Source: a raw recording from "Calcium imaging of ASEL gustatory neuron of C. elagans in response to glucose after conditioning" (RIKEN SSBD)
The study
Adult C. elegans expressing the FRET calcium indicator YC2.60 in the taste neuron ASEL were kept overnight on NaCl-free plates with 100 mM glucose (conditioned) or without it (naive), then held in a microfluidic device while glucose at the nose was stepped. Groups: naive wild type (control), conditioned wild type, conditioned unc-13(e51), a mutant defective in synaptic transmission.

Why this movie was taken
It is one of several recordings of the conditioned unc-13(e51) group, collected to compare ASEL responses between groups. It shows one worm's head in three panels of the same field: CFP (left), YFP (middle), YFP/CFP ratio (right; blue 1.5 or less, red 4.0 or more; higher means more calcium; brightness follows total fluorescence). Ratio colour at dim edges or in autofluorescent tissue is not a calcium readout. 241 frames, about 0.544 s apart, 0 to about 131 s; 0.4 µm per pixel. Glucose starts at 15 mM, drops to 0 mM at about frame 101 (54 s) and returns to 15 mM at about frame 201 (109 s); switch frames are inferred. Background-subtracted and smoothed; no correction for motion, bleaching or bleed-through.

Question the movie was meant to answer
Does the YFP/CFP ratio in ASEL change around either glucose step in this conditioned unc-13 worm, and if so when and in which direction?

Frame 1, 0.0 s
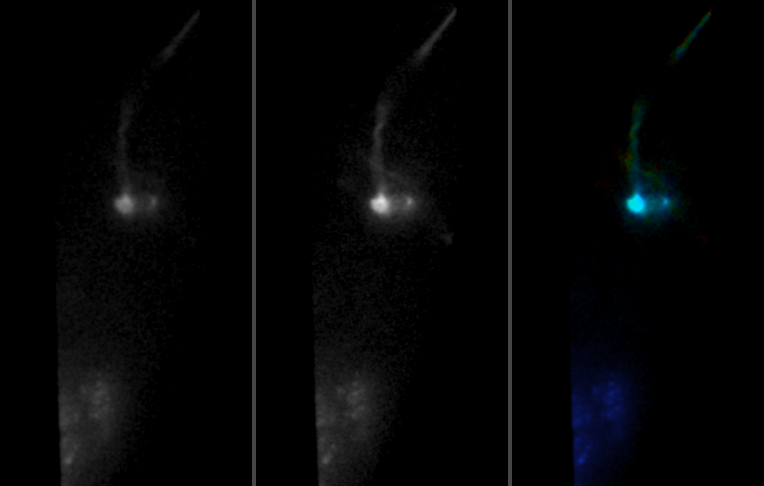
The taste neuron ASEL is sitting at what looks like a resting calcium level while the nose is bathed in 15 mM glucose, although one frame cannot show whether that level is steady. Its bright cell body sends a thin dendrite forward to the nose tip, where the sensory ending lies. The dim gap along the dendrite is probably a stretch out of focus. The smaller spot beside the soma may be part of its axon or another labelled cell. The speckled tissue farther back is probably gut autofluorescence.

In salt sensing, ASEL is known as an ON cell: a concentration rise acts through receptor guanylyl cyclases and cGMP-gated TAX-2/TAX-4 channels to depolarise the cell, and calcium enters. Whether glucose uses this route is not shown here. In YC2.60, calcium-bound calmodulin wraps its M13 peptide, increasing energy transfer from CFP to YFP and raising the ratio.

The experiment will remove glucose, then restore it, after overnight conditioning. UNC-13 primes synaptic vesicles, so its loss strongly reduces synaptic input; a surviving response would favour sensing within ASEL, though peptides or gap junctions could still contribute.

The soma's ratio is in the lower-middle of the scale, well below its ceiling, leaving room to detect a rise or a fall.

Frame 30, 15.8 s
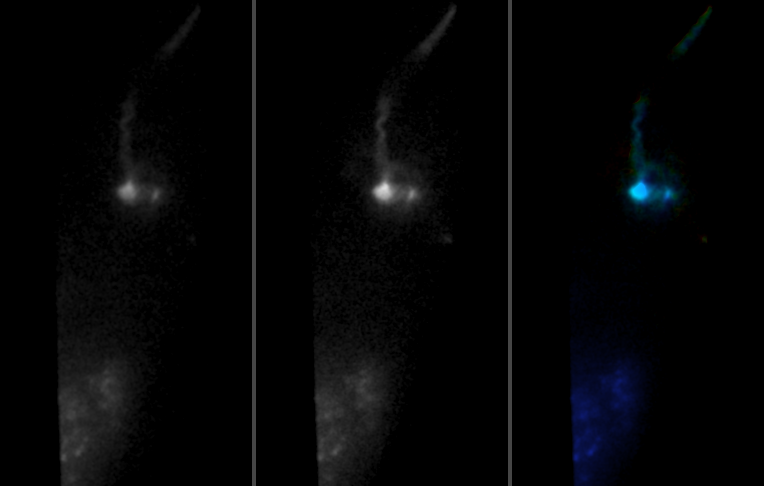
ASEL's calcium baseline seems to settle slightly lower while glucose is still at 15 mM. The soma's ratio falls modestly within the first 3 to 8 s, then edges partway back up by 13 to 16 s. The opening level, which I called resting, was therefore not yet steady.

No glucose step occurs here, so the dip cannot be a response to one. Calcium may be relaxing after handling or the start of illumination, or the YFP may be adjusting to the excitation light. The partial recovery argues against steady bleaching alone, though motion and focus could also contribute.

The head tissue has shifted a little: the soma and gut moved toward the nose while the nose tip barely moved, and the dendrite now bends in small waves, as a slack process does under compression. UNC-13 loss severely impairs movement without abolishing it, but fluid pressure could also push the worm. This early drift sets a minimum size for any convincing step response.

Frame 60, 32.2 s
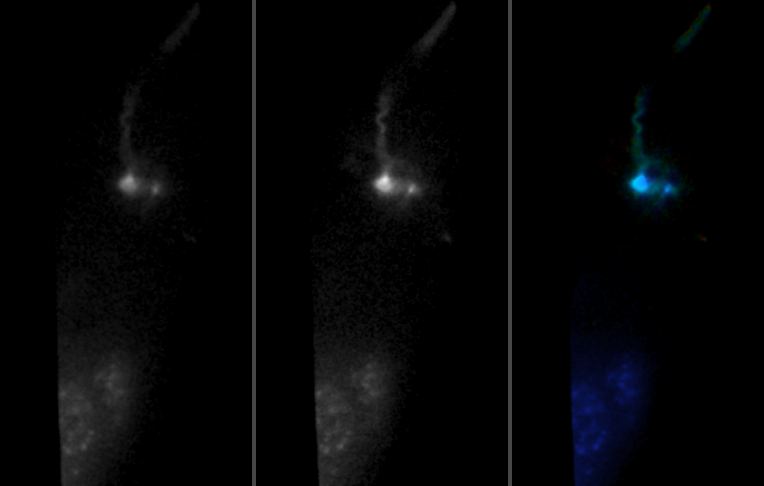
ASEL is holding a roughly steady calcium baseline in constant 15 mM glucose, with no sustained rise or fall. The soma's ratio wavers: slightly lower by about 21 s, higher at 24 to 27 s, then lower again by 29 to 32 s. These swings stay small and reverse within seconds, so they look like fluctuation, not a response. The partial recovery I noted at 13 to 16 s may therefore have been part of this wavering, and it is weaker evidence against bleaching than I suggested.

The soma shifts slightly toward the nose near 24 s, eases back, and shifts forward again by 32 s, while the nose tip stays nearly fixed and the dendrite remains wavy. Weak muscle activity or chamber pressure could do this. The ratio is higher in the first forward position but not the second, so position alone does not set it.

A convincing response to glucose removal must exceed this wavering and follow the switch.

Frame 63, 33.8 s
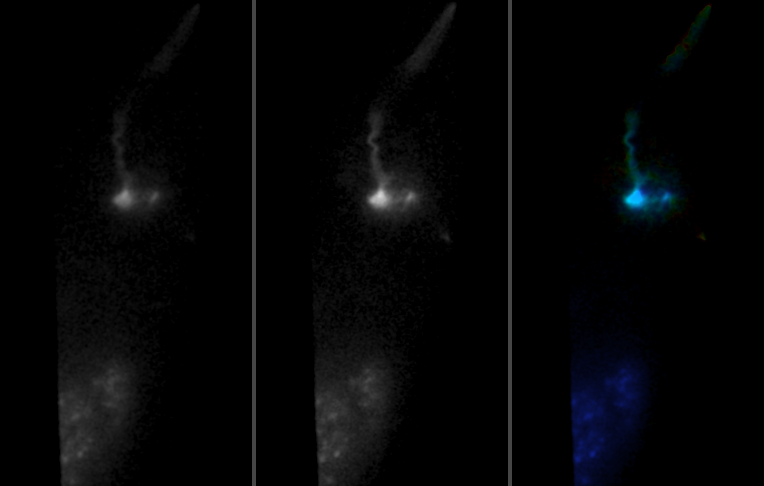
ASEL is carried backward with the tissue around it while glucose stays at 15 mM, and its calcium shows no clear response. The soma slides away from the nose by about 6 µm over 1.6 s, undoing the forward shift I noted at 32 s. The nose tip hardly moves and the gut follows by only about a third as much, so the tissue between them is being displaced rather than the whole worm sliding. Muscle contraction in the head or pharynx, or relaxation after one, could do this; chamber pressure is also possible.

The dendrite stays wavy as the soma retreats, so this pull has not taken up all its slack. The soma's outline and the smaller spot beside it also change, suggesting slight rotation or a focus shift.

The soma's ratio edges up at most slightly by the end, within its earlier wavering. With movement at the same moment and no glucose step, this is not evidence of calcium entry.

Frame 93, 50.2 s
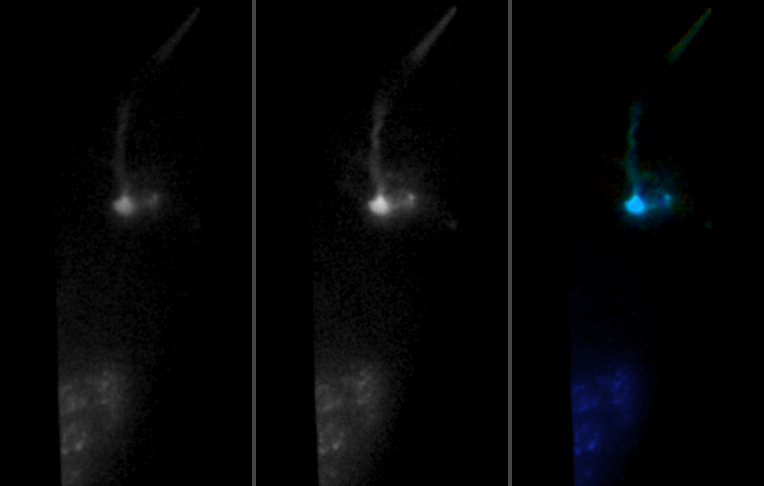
ASEL reaches the end of its first 15 mM glucose period with calcium near its established baseline and no sustained trend. The soma's ratio dips slightly to about 42 s, then edges back to near its starting level by 50 s. This is comparable to the earlier wavering and happens without a glucose change, so it supplies a reference level for the removal expected near 54 s.

The head tissue is still moving. The soma rides forward at 39 s, slips back by 42 s to slightly behind its starting place, and then stays nearly still. The dendrite's waves flatten as the soma settles back, so the retreat now seems to take up some of the slack that remained at 34 s. Its anterior stretch also looks thinner, probably from a change in focus or rotation.

A faint link between soma and side spot is clearer from 42 s. This slightly favours the spot being part of ASEL's axon, though an overlapping process is possible.

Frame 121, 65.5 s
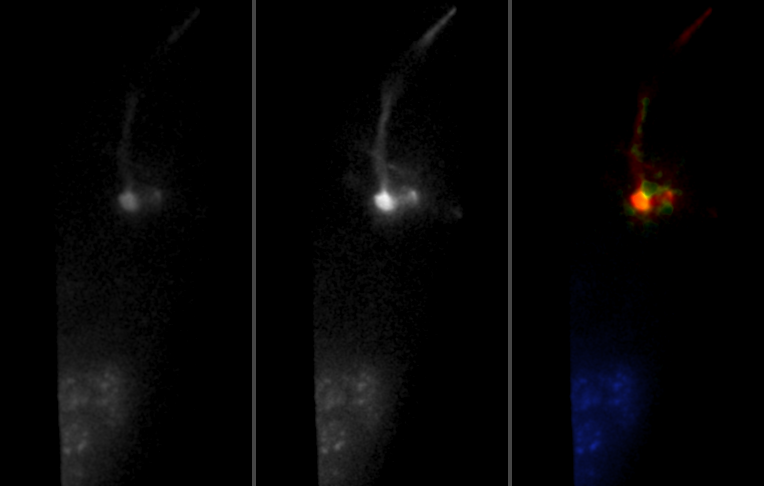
ASEL responds to glucose removal with a large, sustained calcium rise. The soma's ratio is still at baseline, about 1.9, at 54.0 s, begins to lift at 54.6 s, is halfway up by about 55.3 s and near the top of the scale, about 3.8, by 57.9 s. It then holds high through 65.5 s apart from a brief dip to about 3.5 at 60 s. CFP dims by about a third while YFP brightens by a similar fraction, as expected when YC2.60 binds calcium. The gut shows no step and the soma moves only slightly, so drift or a change in illumination is unlikely.

The dendrite and side spot rise within the same frame or two as the soma. The sampling cannot show whether calcium rose first in the dendrite. The spot's matching rise further favours its being part of ASEL.

A rise on removal is opposite in sign to ASEL's known response to salt. Removal probably depolarises the cell and opens calcium channels, with continued entry holding the plateau; for salt, the soma's calcium rise needs the L-type channel EGL-19 (PMC6401061). Its survival in unc-13 favours sensing within ASEL, though peptides, gap junctions or an osmotic effect remain possible.

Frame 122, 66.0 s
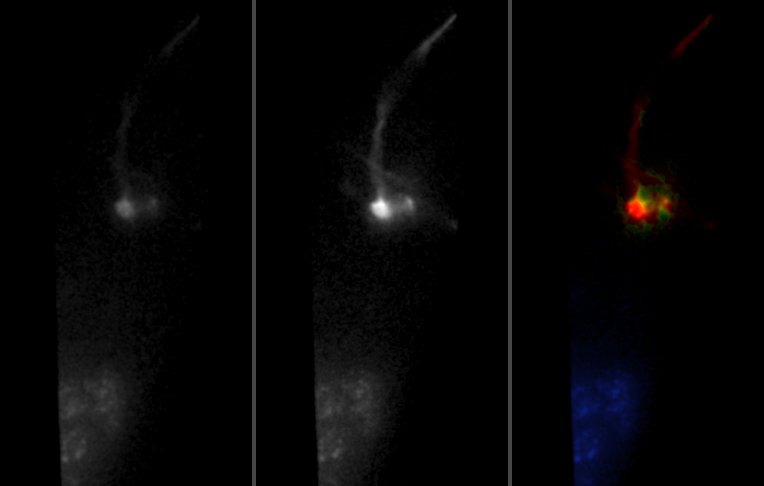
ASEL keeps its calcium high in zero glucose, about 12 s after the inferred removal, while the whole visible head slides back together. Within one frame interval the nose tip, dendrite, soma, side spot and gut all shift backward by about 3 µm, so the tissue between them neither shortens nor stretches noticeably. This differs from 33.8 s, when the soma slid and the nose stayed nearly fixed. The dendrite keeps its length but bows more smoothly, so it is carried along rather than stretched.

Because nose and gut move alike, the pull probably comes from farther back: a brief body-muscle contraction, still possible with the weak transmission left in unc-13, or a pressure change in the chamber. Nothing here ties it to ASEL's activity.

The soma's ratio edges slightly higher, but within its plateau wavering. I would read this as a continuing plateau, not a second calcium rise.

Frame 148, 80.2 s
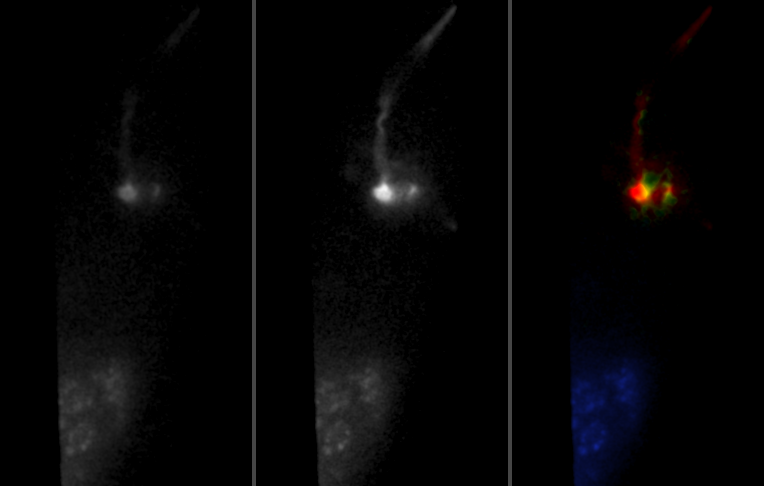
ASEL keeps its calcium high through about 26 s of zero glucose, showing little adaptation. The soma's ratio dips from about 3.8 to 3.5 near 70 s and recovers by 72 s, and later dips at 75 and 79 s are smaller and briefer. It ends near its starting level and far above the pre-removal baseline of about 1.9. The slight increase at 66 s therefore did not begin a second rise.

Holding this level probably requires continued calcium entry to balance pumping and buffering, perhaps because glucose removal keeps the sensory pathway active. Cell-intrinsic sensing remains the favoured explanation. CFP and YFP each hold their level, so the plateau is not made by the ceiling of the ratio display, but slow adaptation could still be hidden if YC2.60, which binds calcium tightly, is near saturation.

The head slides back again by 71 s, nose, soma and gut together, and then recoils unevenly: the soma jumps forward by 73 s while the nose lags, and the dendrite buckles into waves again. The nose later creeps forward. This fits compression of tissue between nose and soma, with muscle or chamber pressure as possible causes, and does not consistently track ASEL's ratio.

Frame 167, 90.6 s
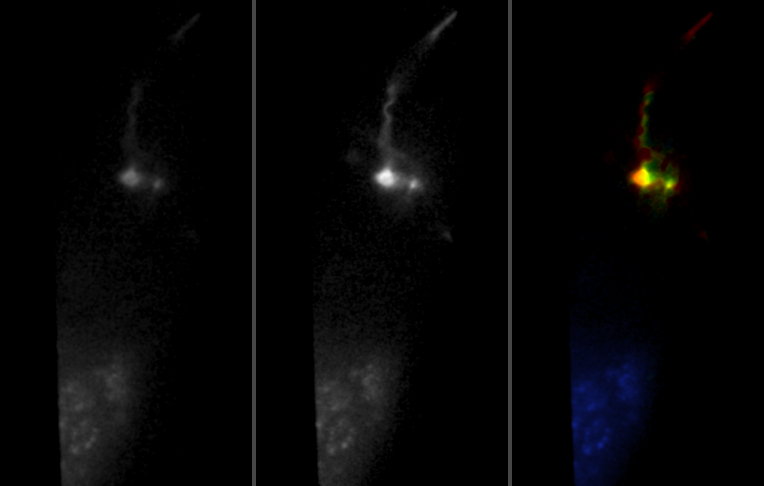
ASEL's calcium dips for several seconds while glucose is still absent, lower and for longer than in the brief dips at 60 and 70 s, so its response to removal is becoming less steady. The soma's ratio slips by 84 s, recovers at 85.2 s, then falls to about 3.4 by 89.0 s and is only slightly higher at 90.6 s. It remains far above its pre-removal baseline of about 1.9. CFP in the soma brightens, the side spot and proximal dendrite also shift lower, and the gut shows no matching change, so a general lighting change is unlikely.

This dip precedes the inferred glucose return by almost 20 s. Sensory adaptation or calcium-channel inactivation may be reducing entry, letting pumps and buffers lower calcium; a late loss of sensor saturation could make the onset look delayed.

Movement is a real caveat. The soma edges toward the nose as the tip slips slightly back, buckling the dendrite further, and the 85.2 s recovery coincides with a small backward shift. However, the ratio differs at nearly matching positions, and the farthest forward position is not the lowest, so movement alone fits poorly.

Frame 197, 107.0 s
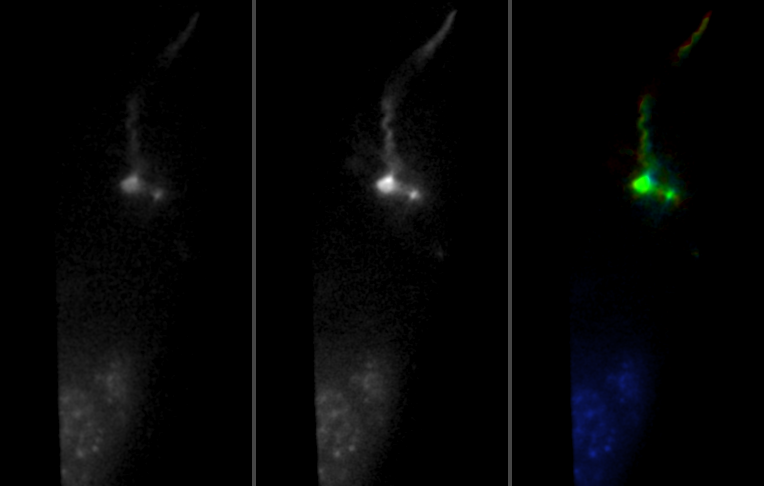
ASEL's calcium is now falling in swings while glucose is still absent, so the response to removal is losing its stability. The soma's ratio climbs back to its earlier plateau, about 3.8, by 95 to 98 s, drops steeply to about mid-scale, near 2.8, by 102 s, partly recovers to about 3.3 at 104.3 s, and drops again to about 2.7 by 107.0 s, still well above the pre-removal baseline of about 1.9. The fall at 89 s was therefore a reversible dip.

The side spot and dendrite near the soma broadly follow, CFP rises as the ratio drops, and the gut stays flat. Soma position is similar at 98.8 and 107.0 s but the ratio differs greatly, which weakens movement as the cause.

Calcium entry may be turning intermittent as sensory adaptation or channel inactivation reduces it, with pumps clearing calcium between bursts. Because these drops precede the inferred glucose return at 109 s, a further fall after that step could not simply be credited to glucose.

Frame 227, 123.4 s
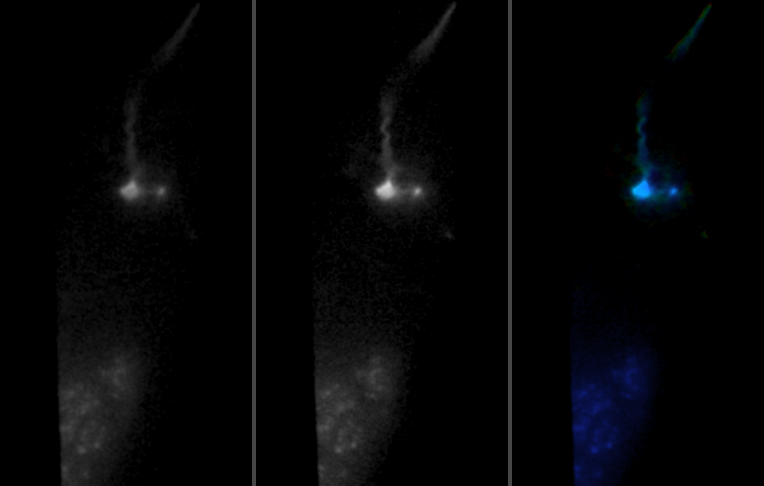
ASEL's calcium now falls without rebounding, ending its response to glucose removal, and restoring 15 mM glucose brings no visible rise. The soma's ratio drops from about 2.7 at 107.0 s to 2.2 at 112.4 s, across the inferred return at 109 s, then creeps down to about 1.9 by 118 to 123 s. The dendrite and side spot follow, while the gut stays flat.

The fall was already under way, and it does not steepen at 109 s, so glucose cannot take all the credit. Still, the rebounds seen in zero glucose stop after the return, as expected if glucose suppresses the activity that kept calcium entering. Continued adaptation remains possible. Pumps probably clear the remaining calcium, and slow release from high-affinity YC2.60 could lengthen the tail.

The soma moves backward to 115.2 s, forward to about 122 s and back again as the ratio settles, so movement is an unlikely cause. The final level matches the pre-removal baseline of about 1.9, so calcium entry and clearance have returned to their earlier balance; the slightly higher first seconds of the recording were the exception.

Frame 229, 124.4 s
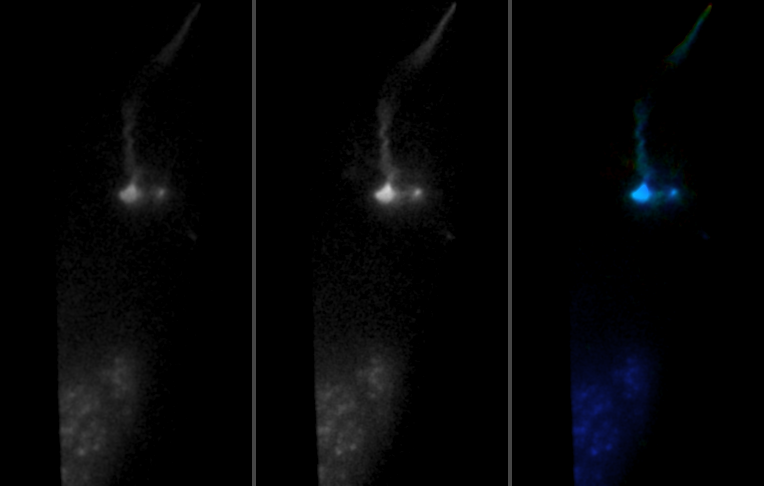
ASEL stays at its low calcium level about 15 s after the inferred return to 15 mM glucose, with no rebound and no delayed rise. The soma's ratio is essentially unchanged over this second, close to its pre-removal baseline. Any residual decline is too slow to see here, which fits calcium entry and clearance being nearly balanced again. The higher ratio at the nose tip lies on a dim edge, so it is not evidence of calcium entering the sensory ending.

What changes is the tissue. The soma holds still until 123.9 s, then slips backward by about 1.6 µm by 124.4 s; the gut moves back about half as much and the nose tip stays put. The pull is thus graded along the head, much as at 33.8 s, probably through weak body-muscle activity or chamber pressure. The dendrite's waves flatten a little as slack is taken up. ASEL's ratio does not follow this movement, so the low reading is unlikely to be an effect of position.

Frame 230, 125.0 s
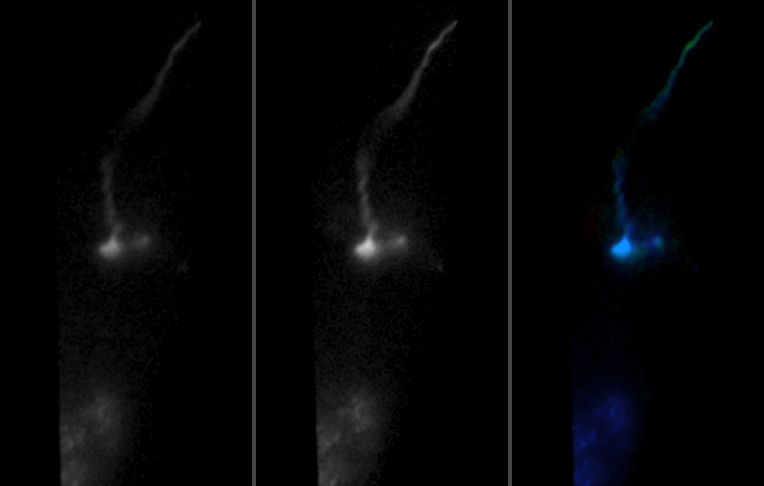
ASEL keeps its calcium low in restored 15 mM glucose even as the head tissue is abruptly pulled backward around it. The slight retreat at 124.4 s grows into a much larger displacement within one frame interval. The soma moves farthest, the gut most of that distance, and the nose tip clearly less, although it started near the edge of the field. This differs from 66.0 s, when the nose and soma retreated together. The tissue between nose and soma therefore lengthens, and the dendrite straightens and spans a greater distance as it takes up slack, though small waves remain.

Residual body-muscle activity in unc-13 or a chamber pressure change could do this; the speed does not distinguish them.

The soma's ratio, like the dendrite's, is at most slightly lower. The blurred gut suggests motion or defocus, so I would not call that a calcium drop. Such a large pull without a rise further weakens movement as the explanation for the glucose-removal response.

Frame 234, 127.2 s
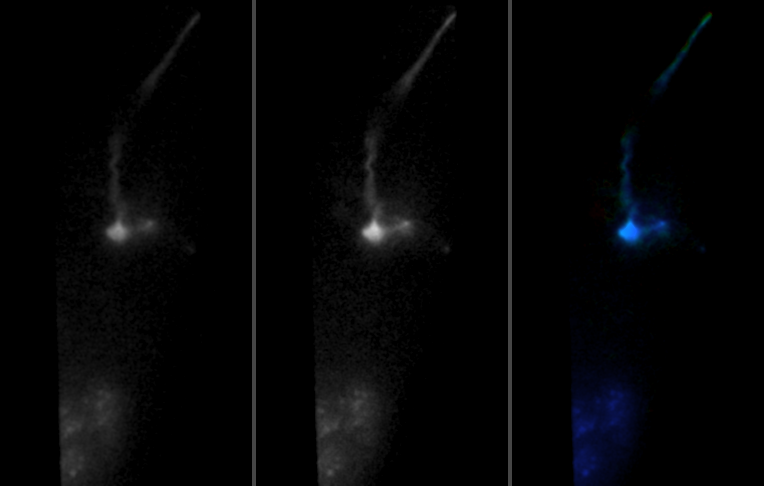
ASEL's calcium stays low about 18 s after the inferred return to 15 mM glucose, while the head tissue finishes its backward pull and then recoils. The soma and gut retreat further to 125.5 s as the nose tip barely moves, then all three ease forward over about 1.6 s, the soma and gut farther than the nose. The space between nose and soma shortens again and the proximal dendrite returns to tighter waves, so its straightening at 125.0 s was slack being taken up, not lasting extension. Release of a brief body-muscle contraction, or of chamber pressure, would fit this.

The soma's ratio slips from about 1.83 to 1.75 and does not recover as the tissue comes back, which leaves it about 7% below its level just before the pull. This may be a small further fall in calcium, or a slight rotation that brings a different part of the cell into focus. Calcium entry shows no sign of resuming, and pulling the tissue does not appear to drive ASEL.

As the tissue settles, the link between soma and side spot appears as a continuous process, further favouring the spot being part of ASEL's axon; an overlapping process remains possible.

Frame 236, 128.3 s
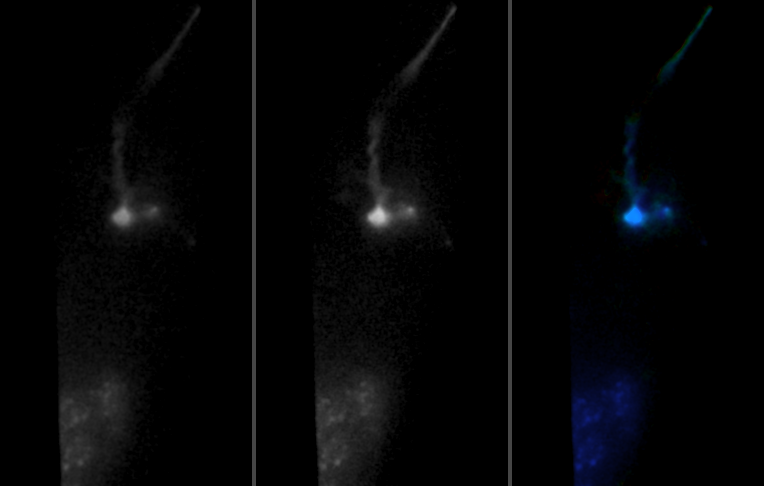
ASEL stays at its low calcium level about 19 s after the inferred glucose return, while the recoil of the head tissue continues unevenly. The soma eases toward the nose by 127.7 s, then moves much farther by 128.3 s. The nose tip advances only in that second step and less than the soma, and the gut gains only a little over half the soma's distance. The tissue between soma and gut therefore lengthens as the nose-to-soma stretch shortens, in much the same proportion as earlier in the recoil. Uneven elastic return after a muscle contraction would fit, as would a release of chamber pressure.

The soma's ratio does not follow the faster movement, and the side spot and proximal dendrite stay at similar low levels, so there is still no sign of renewed calcium entry anywhere in the visible cell.

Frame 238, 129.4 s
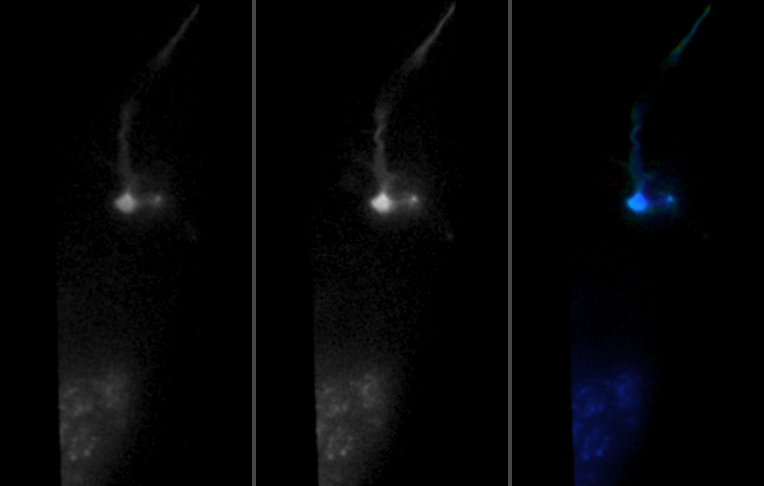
ASEL's calcium stays low about 20 s after the inferred glucose return, while the recoil of the head nearly runs out. The soma makes another clear advance toward the nose, about 5 µm, by 128.8 s, then barely moves by 129.4 s. The gut advances with it by about two thirds as much, so the tissue between soma and gut lengthens only slightly further. The visible nose tip gains only a little, although it is so near the field edge that its advance may be underestimated. The dendrite's proximal waves travel forward with the soma and tighten slightly, consistent with slack returning as a weak contraction or chamber pressure finishes releasing.

The soma's ratio does not change through this surge and slowdown, so there is still no sign of renewed calcium entry or a delayed response to glucose. The side spot sharpens, its ratio stays close to the soma's, and the process joining them is visible, in keeping with the spot being part of ASEL's axon.

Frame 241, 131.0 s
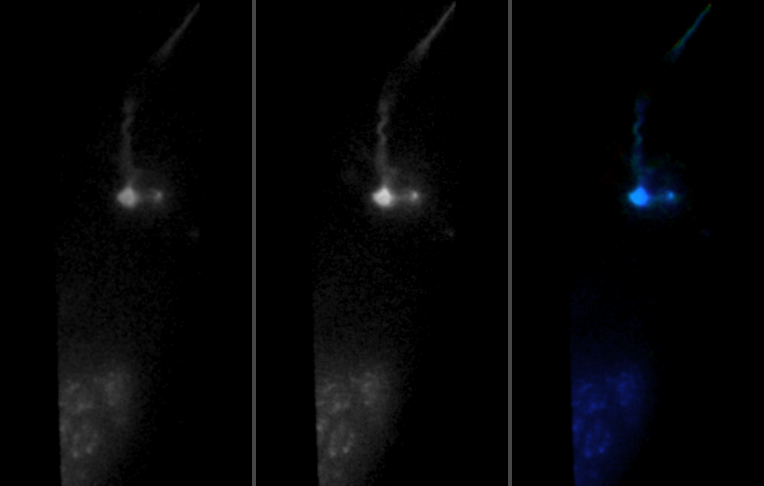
ASEL ends the recording with low calcium, about 22 s after the inferred return to 15 mM glucose. The soma's ratio is at most slightly higher than at 129.4 s, within its usual small fluctuation, and the gut stays flat, so calcium entry has not visibly restarted.

The head's recoil had not quite run out at 129.4 s, as I suggested: the soma creeps toward the nose until 130.5 s, then nearly stops, while the nose tip hardly moves and the dendrite stays wavy. This slow finish fits elastic tissue settling after a weak contraction or a pressure release.

For the question asked, this conditioned unc-13 worm shows a large ASEL calcium rise soon after glucose removal, but no rise on its return. The decline began before that return, so adaptation and glucose suppression cannot be separated here. The rise does not require normal UNC-13 function, favouring sensing within ASEL; one worm cannot show whether conditioning created it or exclude an osmotic cause.

